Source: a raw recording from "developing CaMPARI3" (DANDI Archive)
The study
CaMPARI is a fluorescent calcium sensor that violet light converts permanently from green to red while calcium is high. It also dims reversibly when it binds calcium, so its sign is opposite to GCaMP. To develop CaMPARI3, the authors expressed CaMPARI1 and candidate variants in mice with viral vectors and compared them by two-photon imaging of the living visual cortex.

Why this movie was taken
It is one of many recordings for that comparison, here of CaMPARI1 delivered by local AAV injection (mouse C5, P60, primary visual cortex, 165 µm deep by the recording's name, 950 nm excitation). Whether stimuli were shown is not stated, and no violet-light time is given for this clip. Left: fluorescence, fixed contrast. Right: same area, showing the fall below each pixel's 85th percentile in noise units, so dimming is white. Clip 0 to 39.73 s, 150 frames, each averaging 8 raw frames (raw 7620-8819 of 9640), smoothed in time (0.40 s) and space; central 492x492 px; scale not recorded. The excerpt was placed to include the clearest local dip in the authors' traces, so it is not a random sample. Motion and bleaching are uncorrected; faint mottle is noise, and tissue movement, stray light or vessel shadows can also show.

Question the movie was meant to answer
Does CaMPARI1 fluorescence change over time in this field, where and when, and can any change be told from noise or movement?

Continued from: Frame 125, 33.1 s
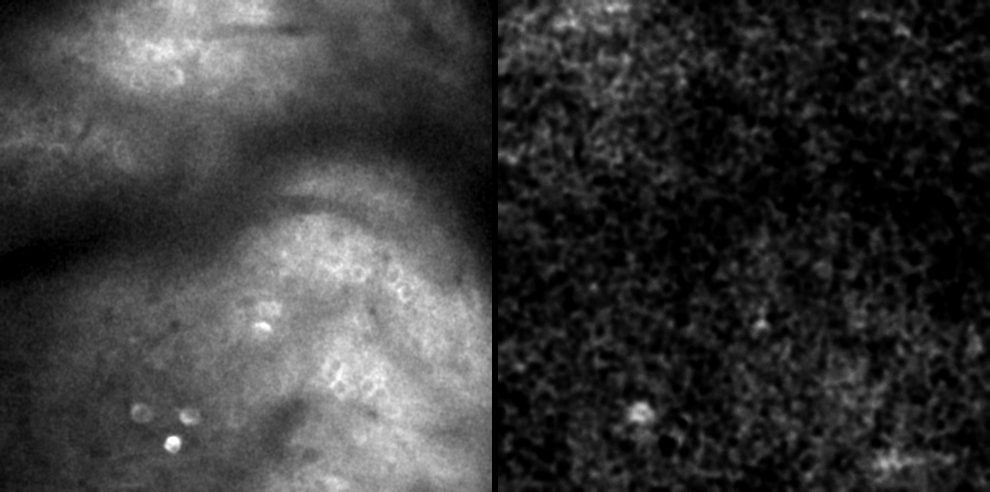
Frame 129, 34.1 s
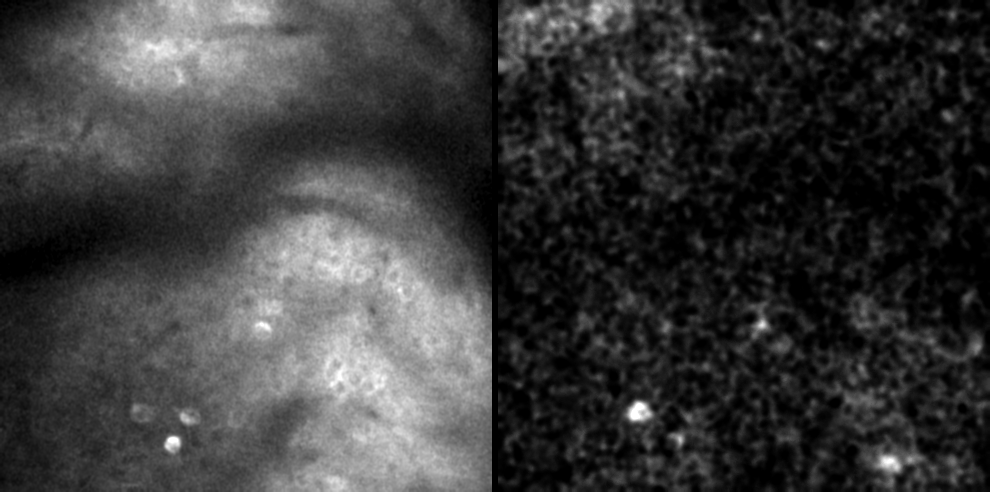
The field reaches its deepest dimming and the cortex shifts slightly sideways, while two cells stand well below their surroundings. The lower-cluster ring cell dims further through 34.1 s, losing about 40% of its brightness above background, and its outline grows fainter. The brightest cell beside it loses light along one edge, from about 33.3 s, while its body stays bright. Calcium should not spare most of a filled soma, and the loss is on the edge expected from the measured shift, about a fiftieth of a soma width, so displacement is the better explanation there. Such a small sideways shift cannot empty the whole ring cell, though an accompanying depth change might.

The lower-flank patch condenses from a streak into a compact, soma-sized spot by 33.9 to 34.1 s, about 7% below its surroundings. Spiking could dim CaMPARI1 this way, and the same site did so around 22 s, but its timing matches the ring cell and the field.

Neuropil is lowest at 33.6 s, about 8% down in the upper corner and 6% around the lower ring-cell group, and eases only slightly by 34.1 s. The crescent-shaped cell dims with it. Regional synaptic activity or blood volume could produce such a slow, uneven change.

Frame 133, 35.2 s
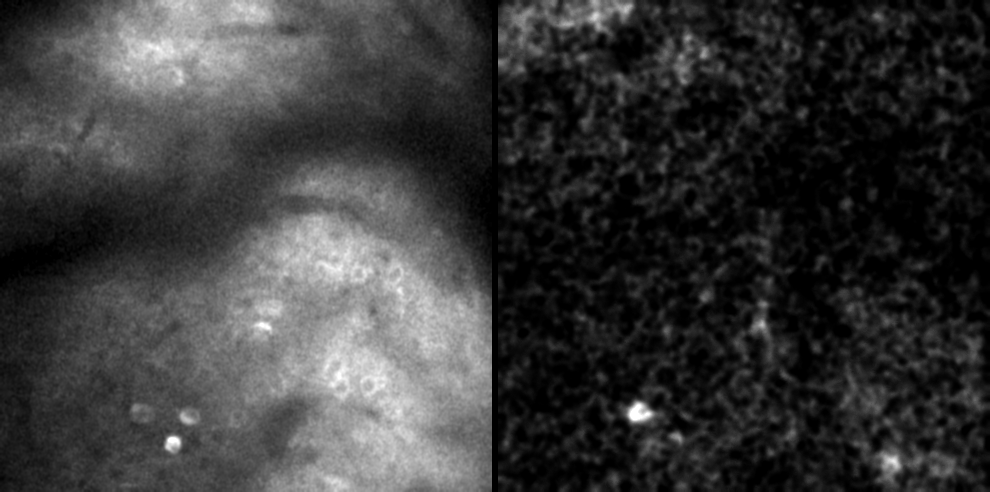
The lower-flank site and the lower-cluster ring cell both stay dim, so neither yet offers the recovery that would help separate calcium from movement. The flank site's compact spot loosens after 34.4 s and its signal weakens by about a fifth, but it remains about 6% below its surroundings at 35.2 s. The ring cell holds its full loss, about 40% of its brightness above background. Sustained spiking could keep calcium high in both, and CaMPARI1's slow release of calcium would smooth any pauses. A tissue state held for over a second, such as a depth offset or added blood, would also do this.

The tissue itself has begun to return: the small sideways shift shrinks, and neuropil brightens by 1 to 2% in the central group and the upper corner. The two cells therefore outlast the peak of the field's change, which modestly supports a cell-specific contribution.

The crescent-shaped cell keeps a persistent spot. A faint straight streak extends from that spot after 34.7 s; without a matching neurite, it cannot be assigned to dendritic calcium. Weak dimming remains widespread on the lower flank.

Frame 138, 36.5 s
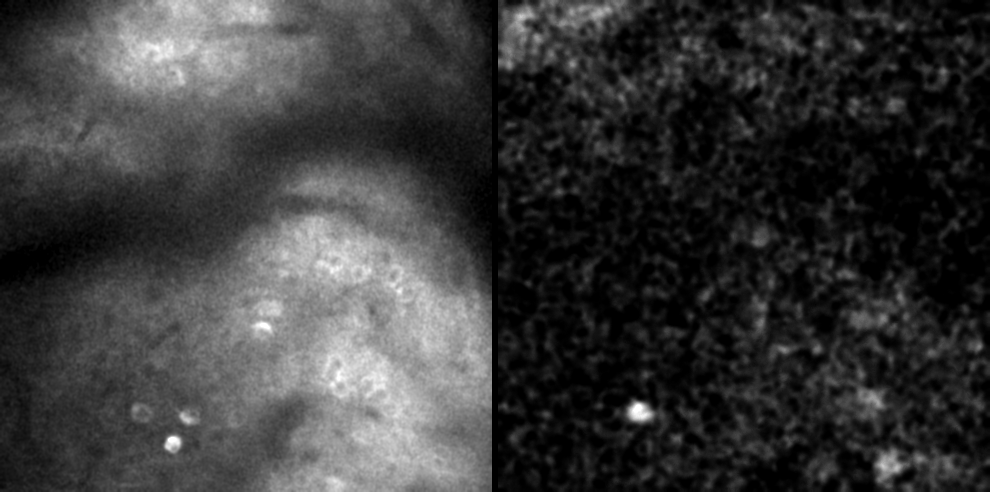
The lower-cluster ring cell and the lower-flank site hold their dimming through 36.5 s, and no new neuron begins a convincing calcium response. The ring cell stays the strongest dimming signal, at about 40% below rest in brightness above background. Its rim recovers very slightly while its interior darkens further, which spiking would not predict and which hints at a small change in the depth at which the cell is cut. The edge loss beside the brightest cell roughly halves by 36.0 s as the sideways shift shrinks.

The lower-flank site remains about 6 to 7% below its surroundings and its spot broadens. More than two seconds at this level is long for one burst, so repeated spiking would be needed if calcium is responsible.

A diffuse patch at the edge of the lower ring-cell group strengthens gradually from about 35.7 s. Local neurite calcium could do this, but neuropil there is also about 6% down, so a regional change is equally plausible. The crescent-shaped cell recovers a little and its spot and streak fade. A short patch appears beside it, without a matching soma or neurite.

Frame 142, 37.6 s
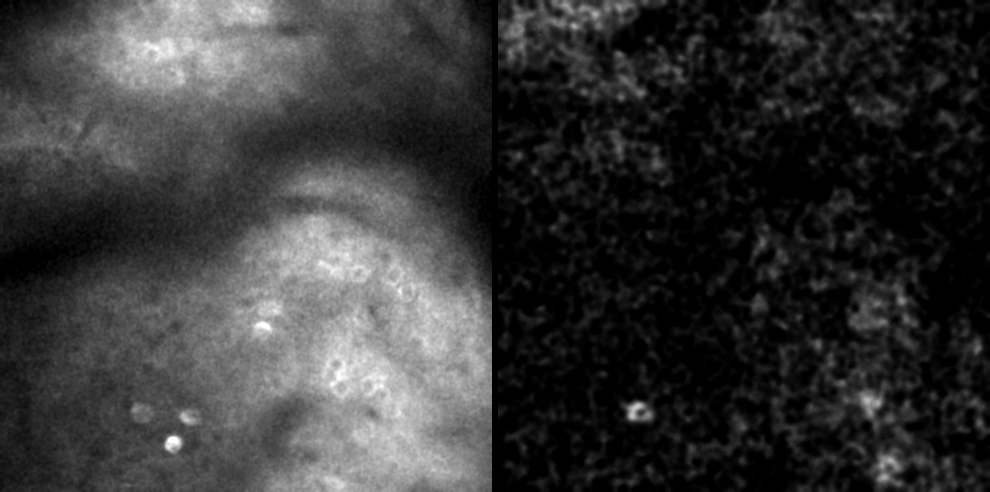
The lower-cluster ring cell begins to recover, and the pattern points to its focal position changing rather than to calcium clearance alone. In the dimming map the centre of its spot brightens first, turning a nearly filled spot at 36.5 s into a hollow ring by 37.1 to 37.6 s. Meanwhile its dark interior fills in until the soma looks like a faint, even disc. Calcium unbinding should mainly brighten the CaMPARI1-rich cytoplasm, whereas a focal plane moving from the nucleus back toward the cytoplasmic cap would restore the centre first. This concerns the recovery and does not show what caused the earlier loss.

The tissue does not return everywhere together: the central group brightens slowly, while neuropil around the lower ring-cell group stays about 6% down. An uneven shift or regional activity could produce that difference.

The patch at the edge of the lower ring-cell group persists, and the lower-flank site weakens only slightly. The first has no clear soma outline, and the second only a faint one, so slow calcium and displacement remain unresolved. The short patch beside the crescent-shaped cell disappears by about 37.1 s, and no neuron begins a convincing response.

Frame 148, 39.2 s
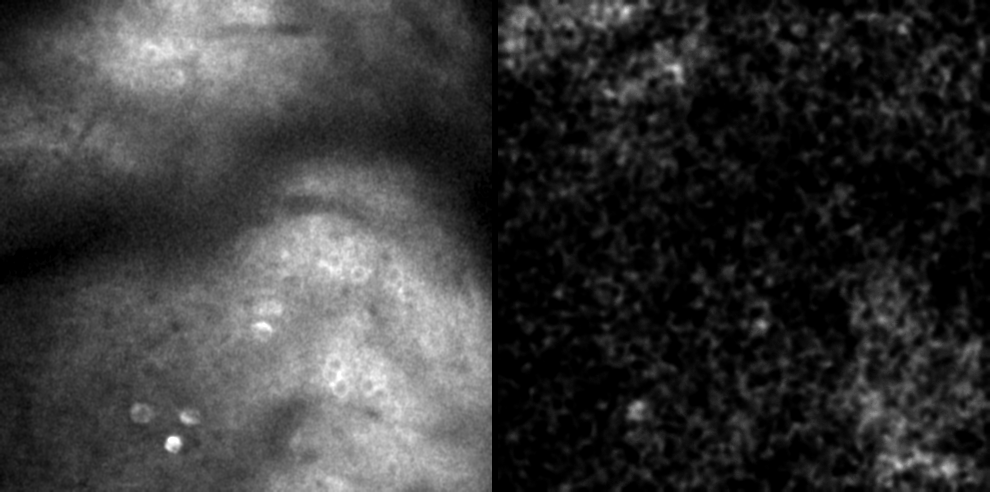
The lower-flank site recovers quickly and the ring cell in the lower cluster continues to recover. The flank site rises from about 5% below its surroundings near 37.3 s to almost level by 38.4 s, then begins to dim again with the neuropil at 39.2 s. That return is fast for CaMPARI1, so a shared or positional change may have contributed.

The ring cell's hollow ring in the dimming map weakens through 38.1 s and becomes a small, faint spot by 38.7 to 39.2 s, as the soma regains a distinct rim around a duller centre. Rim and centre both return to about four fifths of their resting brightness above background. The rim brightened while the centre slipped back a little, so the even disc seen at 37.6 s was brief; calcium unbinding could restore the rim, while the centre's reversal suggests a further small depth change.

The ring-shaped soma in the upper neuropil dims modestly, strongest at 39.2 s, and the crescent-shaped cell regains a weak spot. On the flank side, neuropil dimming spreads gradually from about 38.4 s, reaching about 7% on the lower flank, and absorbs the compact patch at the edge of the lower ring-cell group. Shared neurite calcium or a tissue-wide change could cause this; no single soma stands out.

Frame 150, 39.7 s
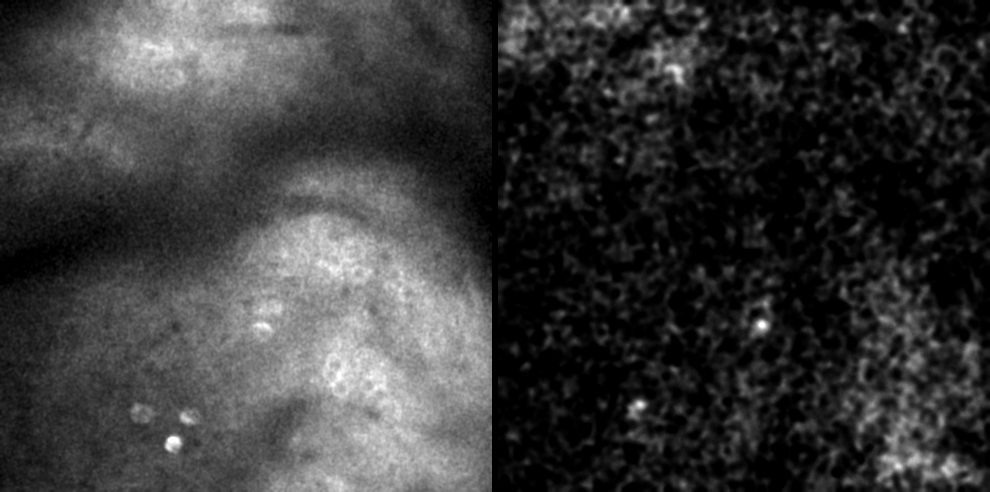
The crescent-shaped cell dims again as the clip ends, together with much of the flank-side and upper neuropil. Its spot strengthens steadily from 39.2 to 39.7 s, becoming the strongest signal in the field. The cell has dimmed with the wider tissue each time before, which suits a shared cause such as common activity, blood volume or slight movement better than an isolated burst, though calcium entry could contribute. Its cap looks thinner, but a clipped cell that dims would look so anyway. The recording stops before any recovery could test this.

The lower-cluster ring cell keeps a small, tight spot, so its recovery has stalled. Neuropil dimming strengthens to about 8% low on the flank and persists in the upper tissue; mottle also rises, perhaps because temporal smoothing has fewer frames at the end.

Overall, CaMPARI1 fluorescence changes repeatedly, and much of this is a slow, field-wide dimming that carries several cells with it. The flank neuron's two dips remain the best calcium candidates because they far exceed the changes in its neighbours, without proof of spiking.

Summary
Neurons in mouse visual cortex express CaMPARI1, which dims reversibly when spiking raises calcium and brightens as calcium falls and the sensor, rather slowly, lets it go. Sensor fills the neuropil and the cytoplasm of ring-shaped somata. The whole field dims by a few per cent several times, and a bright crescent-shaped cell follows it each time, as in the first 6.4 s. The flank neuron dimmed from about 8.0 s, held at about 12% below its surroundings to 10.4 s, was two thirds recovered by 12.3 s and back at rest by about 17 s. It dimmed again from 20.0 s, reached about 14% below its surroundings at 21.6 s, was half recovered by 22.9 s, paused, and was nearly level by 24.5 s. A lower-flank site, the ring soma in the upper neuropil and a ring cell in the lower cluster dimmed around this second dip, the last deepest at 23.5 s; the field was quiet by 28.5 s. From about 31.7 s the lower-cluster ring cell dimmed again, strongest from 34 to 36.5 s, and largely recovered by 39.2 s. The lower-flank site dimmed in parallel until about 37.5 s, then recovered by 38.4 s. The crescent cell was dimming again at the end.

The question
The movie answers this partly. CaMPARI1 fluorescence clearly changes, and the strongest soma-sized dips stand above noise: the flank neuron at 8.3 to 10.4 s and 20.5 to 22.1 s, and the lower-cluster ring cell and lower-flank site around 23 s and 34 to 36.5 s. Quiet frames near 19 and 29.5 s give the contrast. Separating calcium from movement is harder. The field-wide swings, about 6% in all, go with sideways shifts of at most a fiftieth of a soma width, too small to produce the large dips; depth changes were not measured. Two other CaMPARI1 recordings show similar swings, and blood volume can dim even calcium-insensitive GFP (PMC12119086). The flank neuron is the best candidate: it lost about 15 to 19% while the adjoining ring somata changed little more than the neuropil, and equal or deeper field dimming at 0, 3.2 and 34 s brought no extra loss. The lower-cluster ring cell remains unresolved: its loss follows its cytoplasmic profile and spares its neighbours, but it rises slowly, tracks the field and recovers unevenly. The crescent cell's apparent changes of outline come at least partly from display clipping. No spikes were recorded.

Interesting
The flank neuron dips twice, about 12 s apart, recovering about half its loss in 1.3 s each time, with a slower tail. This could be recurring bursts, perhaps driven by a stimulus or by changes in arousal. Purified CaMPARI1 releases calcium at about 0.3 per second (PMC6202339), so the tail may be the sensor's own. Confidence is moderate that calcium contributes and low about the cause. Volumetric imaging with a calcium-insensitive marker and cell-attached recording would test it.

Broad neuropil dimming accompanies the flank neuron's dips, but from 31.5 s a deeper dimming occurs without one, while other cells dim. Cortical activity might recruit different neurons on different occasions, or blood volume and slight movement might add a shared background. Confidence is low. Recording running, pupil size, vessel width and breathing alongside the same reference marker could separate these.

The brightest cell in the lower cluster looks filled rather than ringed and changes little apart from an edge loss near 34 s that matches a small sideways shift. Heavy expression or poor health could let sensor into the nucleus and blunt its responses, but it may simply be silent or cut through cytoplasm, and its bright interior is clipped in the display. Confidence is low. A depth stack with a nuclear stain, plus evoked spiking, would distinguish these.

